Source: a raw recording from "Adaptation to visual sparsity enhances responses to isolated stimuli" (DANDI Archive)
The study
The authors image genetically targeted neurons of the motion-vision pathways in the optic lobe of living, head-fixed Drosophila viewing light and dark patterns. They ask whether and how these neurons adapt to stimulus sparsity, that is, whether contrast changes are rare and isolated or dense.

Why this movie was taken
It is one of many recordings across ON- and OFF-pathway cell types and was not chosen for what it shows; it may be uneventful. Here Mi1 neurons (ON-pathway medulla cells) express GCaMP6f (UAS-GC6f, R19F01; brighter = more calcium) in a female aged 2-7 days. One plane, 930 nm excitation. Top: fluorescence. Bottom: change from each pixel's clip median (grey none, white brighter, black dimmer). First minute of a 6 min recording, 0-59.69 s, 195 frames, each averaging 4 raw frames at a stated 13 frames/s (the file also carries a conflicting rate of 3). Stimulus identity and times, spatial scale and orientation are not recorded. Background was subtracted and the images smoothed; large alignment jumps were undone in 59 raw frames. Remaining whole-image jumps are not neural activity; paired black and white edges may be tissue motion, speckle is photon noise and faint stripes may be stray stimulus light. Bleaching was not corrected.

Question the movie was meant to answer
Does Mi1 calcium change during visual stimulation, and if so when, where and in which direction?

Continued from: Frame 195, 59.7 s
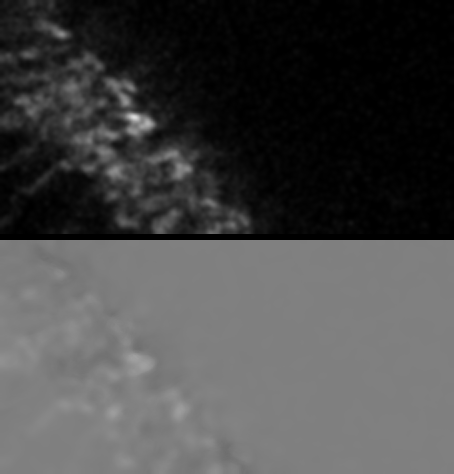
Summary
Mi1 neurons relay brightness increases through the medulla, about one cell per column. From other work, light reduces L1's glutamate release, which with GABA-gated channels lets Mi1 depolarise, admit calcium and drive partners such as T4 (PMC6845231). Here calcium follows three patterns. From 4.3 to 17.2 s the array pulses seven times, about every 2 s, most strongly in the columns at one end; the block beside them and the farther columns peak 0.3-0.6 s earlier and more weakly. From about 19 to 26 s that block holds high calcium. Then four waves cross the whole array, each in about a second. Two run from the first end to the opposite end (26.5-27.4 s and 55.4-56.3 s) and two run back (38.8-39.7 s and 45.8-47.1 s). Between waves the array is mostly quiet, with small local rises and a broad rise at 54.8 s. A last local transient peaks at 58.8 s. Patterned light probably drives these changes, with calcium clearance between them.

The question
The movie answers this largely. Mi1 calcium changes in both directions: up to about four times its quiet level in active columns, and back to or slightly below it afterwards. The clearest evidence is the regular 2 s rhythm and the ordered waves, in which the same arbors can be followed and neighbouring groups change oppositely. The rhythm keeps its timing when the tissue jumps along the band. Only at 38.8 and 39.4 s are the frames blurred; the sharp frames at 39.1 and 39.7 s still give the order. Recoveries late in the clip mean bleaching does not explain the quiet periods. An OFF-pathway Tm1 recording from another fly, also its first minute, shows a similar timetable: seven 2 s pulses ending near 18 s, then sweeps near 27, 38 and 45 s, the first running one way and the next two the other. This makes a shared visual stimulus very likely. Its identity and exact times are still missing, and all times rest on the stated frame rate, so neither stimulus sparsity nor adaptation can be judged.

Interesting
Calcium crosses the array in about a second, twice in each direction. This could be a bright feature moving through visual space, with Mi1 relaying either direction. Confidence is high in the sequences and fairly high in a visual cause. Bars moved both ways, with columns' receptive fields mapped and a calcium-insensitive reference marker co-expressed, would test it.

The end columns' peaks fall by about a quarter over the seven pulses, while the neighbouring block's do not. This could be local adaptation, a changing stimulus, or differences in focus and position between early and late pulses. Confidence is moderate for the decline and low for the cause. Repeating identical flashes after different rest periods, with a reference marker, would separate these.

The block stays high for about seven seconds. Because Mi1 responses to steady light decay in other work (PMC7069908), repeated or rapid local stimulation is a better guess than constant light, though slower clearance in these cells is possible. Confidence is high for the pattern and low for the cause. Identical flashes and steps given to each column, imaged faster, would separate these.

The neurites brighten about two- to fourfold during each wave, close to when the columns near them respond. Calcium may also rise in the axon shafts, letting layers respond together, but light from bright arbors could contribute; confidence is moderate. Fast volumetric imaging of single labelled Mi1 cells with a reference marker would show whether shaft and arbor calcium rise together.

